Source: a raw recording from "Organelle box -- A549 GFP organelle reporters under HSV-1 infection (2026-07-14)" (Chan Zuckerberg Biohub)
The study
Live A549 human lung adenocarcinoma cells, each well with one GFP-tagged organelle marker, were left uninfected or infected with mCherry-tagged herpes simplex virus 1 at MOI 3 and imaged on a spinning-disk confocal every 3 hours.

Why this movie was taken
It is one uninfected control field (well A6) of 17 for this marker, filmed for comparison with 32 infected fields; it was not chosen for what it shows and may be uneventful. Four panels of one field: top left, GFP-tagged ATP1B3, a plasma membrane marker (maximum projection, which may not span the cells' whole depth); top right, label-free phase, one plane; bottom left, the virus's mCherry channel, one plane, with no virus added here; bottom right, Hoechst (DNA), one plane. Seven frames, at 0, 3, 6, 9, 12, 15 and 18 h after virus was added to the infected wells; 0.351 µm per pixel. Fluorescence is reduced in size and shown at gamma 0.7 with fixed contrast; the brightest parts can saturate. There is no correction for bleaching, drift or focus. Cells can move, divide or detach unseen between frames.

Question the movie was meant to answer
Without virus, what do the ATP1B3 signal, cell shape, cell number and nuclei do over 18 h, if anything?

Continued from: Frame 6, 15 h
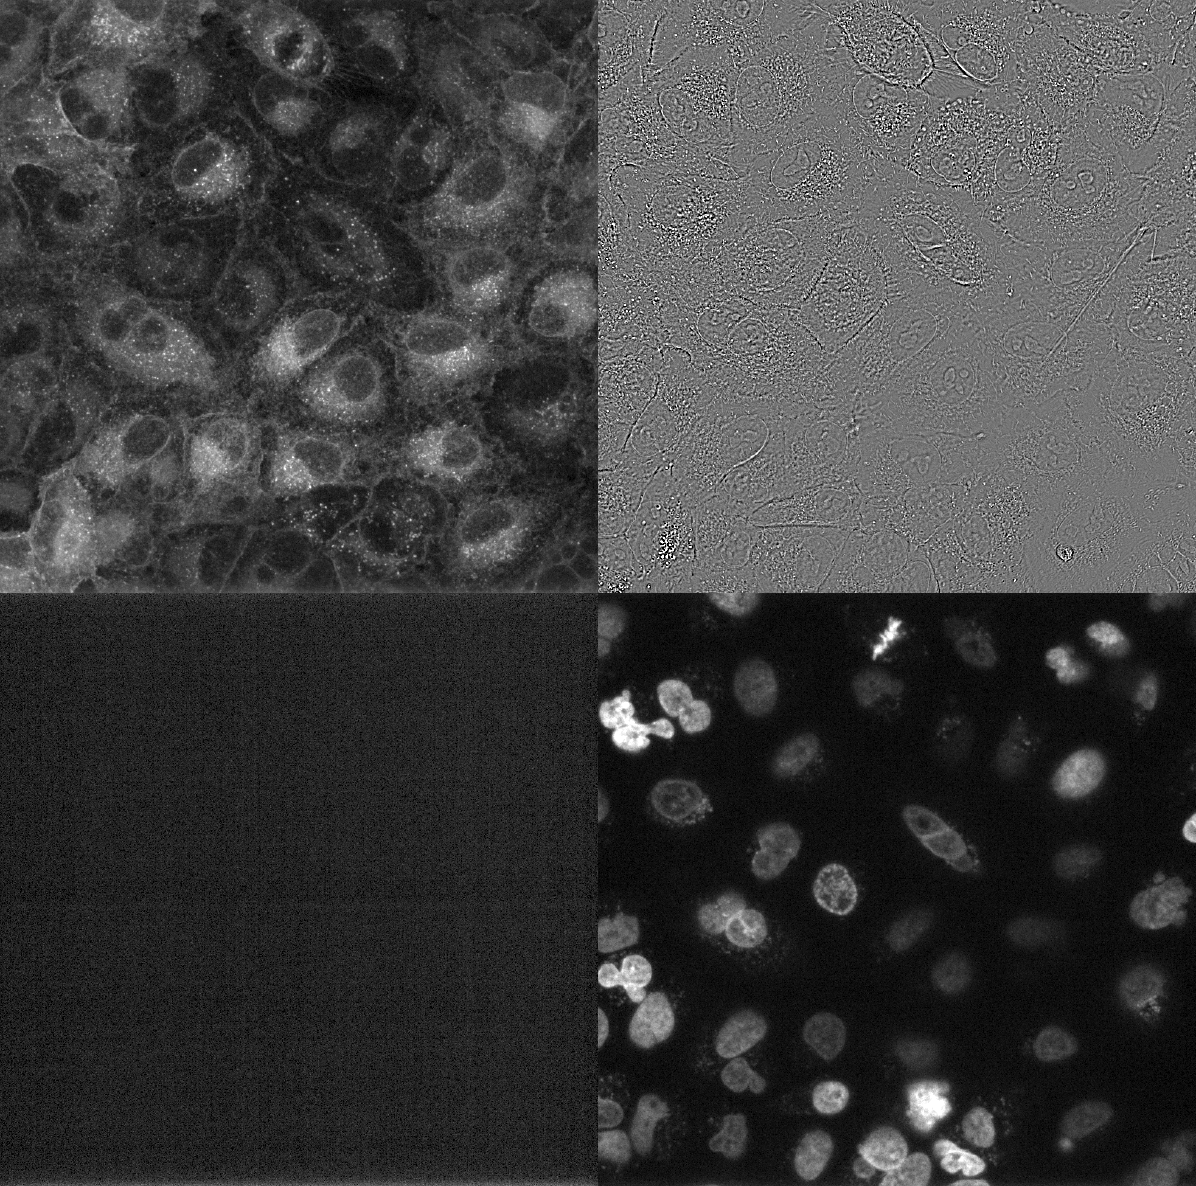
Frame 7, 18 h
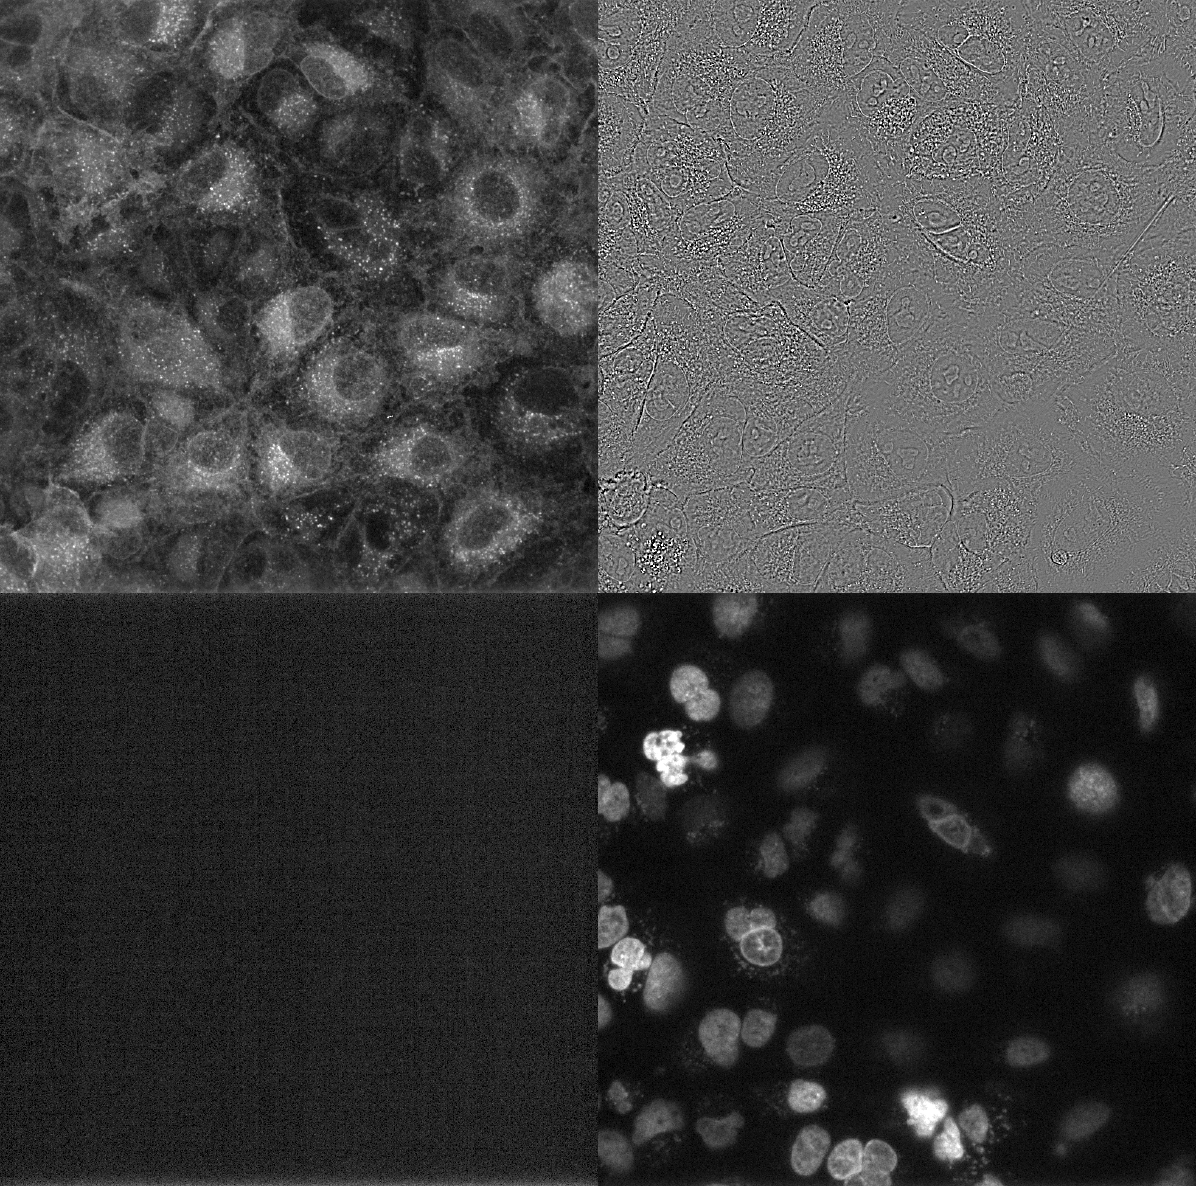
The confluent A549 sheet keeps dividing. The top metaphase cell has left mitosis: its plate is gone and two smaller interphase nuclei flank its position. Each daughter already holds a dense ATP1B3 patch beside its nucleus, probably ER–Golgi membrane regathering after mitosis. The speckled central nucleus and its lobed neighbour have apparently both divided too: four smaller, dim nuclei now occupy their place, each beside its own faint ATP1B3 patch. This supports early condensation in the speckled one, although migration could mimic part of it. A nucleus at upper right has become rounder and coarser, perhaps approaching prophase.

The cell with the bright, multilobed nucleus has moved inward, while an ATP1B3-rich ruffled edge now overlies neighbours nearby. If that edge is its own, this cell remains motile despite a more perforated nucleus. The central cluster now resolves into about three touching lobes, so my “pair” was probably an undercount.

Across 18 h, uninfected cells closed gaps, divided and concentrated ATP1B3 beside many nuclei. Because abnormal nuclei persist without mCherry signal, neither nuclear distortion nor ATP1B3 redistribution alone can indicate infection.

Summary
These uninfected A549 cells form a proliferating, motile sheet. ATP1B3, the tagged Na⁺/K⁺-ATPase β subunit, reports surface membrane and probably protein in transit. At 0 h, cells outline open gaps with fine projections, one small central cell is in apparent anaphase and two rounded cells hold metaphase-like plates. By 3 h the lower plate has given way to two nuclei across a new ATP1B3 contact. By 6 h, spreading and division have left smaller openings. The central gap is all but sealed by 9 h and the field is confluent by 12 h.

Cells then remodel mainly against touching neighbours. Division continues: a clear metaphase plate near the top at 15 h gives way to two interphase nuclei flanking its position by 18 h, and two central nuclei apparently become four.

ATP1B3 puncta are bright at 0 h and about half as frequent per covered area at 3–6 h, recovering slightly by 18 h. From 9 h, marker gathers beside more nuclei, probably in ER–Golgi membrane, and stays there to 18 h. Some lobed, clustered or unusually dense nuclei persist throughout, without visible breakup of the dense ones. mCherry never rises above background.

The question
The movie answers largely. Without virus, cells change from spread, elongated shapes around gaps (about 24% of the field bare at 0 h) to a packed sheet (under 1% at 12–18 h). Approximate counts of nuclei or touching clusters rise from 38 at 0 h to 56 at 18 h. Division contributes (0–3, 15 and 18 h), but migration and focus prevent a growth rate. ATP1B3 shifts from bright puncta toward juxtanuclear patches, while contact lines remain in places. Its signal per covered area falls by about a fifth to a quarter, yet the field total stays within about 10% because cells cover more area. Surface protein itself is unresolved, because cell height, bleaching and focus alter the projection. Nuclei stay variable, with no progressive field-wide collapse. Two other uninfected fields, one from another well, show the same gap closure, rising counts and early loss of puncta, so the course looks typical of this experiment.

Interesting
1. Some cells appear stably multinucleate. On the left, two or three touching lobes persist from 3 to 18 h within an apparent single ATP1B3 outline. This could reflect failed cytokinesis or a lobed nucleus. Moderately sure; test with z-stacks, lamin staining and minute-scale imaging.

2. Extranuclear Hoechst specks surround many nuclei and become several times more numerous from 0 to 18 h, here and in two other uninfected fields. They could be dye in lysosomes, mitochondrial DNA, micronuclei or mycoplasma. The increase is fairly certain, though focus changes affect its size. Test with LysoTracker, mitochondrial-DNA labelling, mycoplasma PCR and a no-Hoechst control.

3. One nucleus low in the field stays extremely dense from 3 to 18 h, near a site where a rounded cell held a metaphase-like plate at 0 h. It could be a nucleus formed by abnormal mitotic exit, two overlapping daughters or simply an unusual nucleus; the lower plate nearby seems to have divided normally. Low confidence, since identity from 0 to 3 h is uncertain. Light can prolong mitosis in other human cells (PMC10620154), so test with a histone reporter, frequent imaging, reduced light and dye, and phospho-H3 and γH2AX staining.

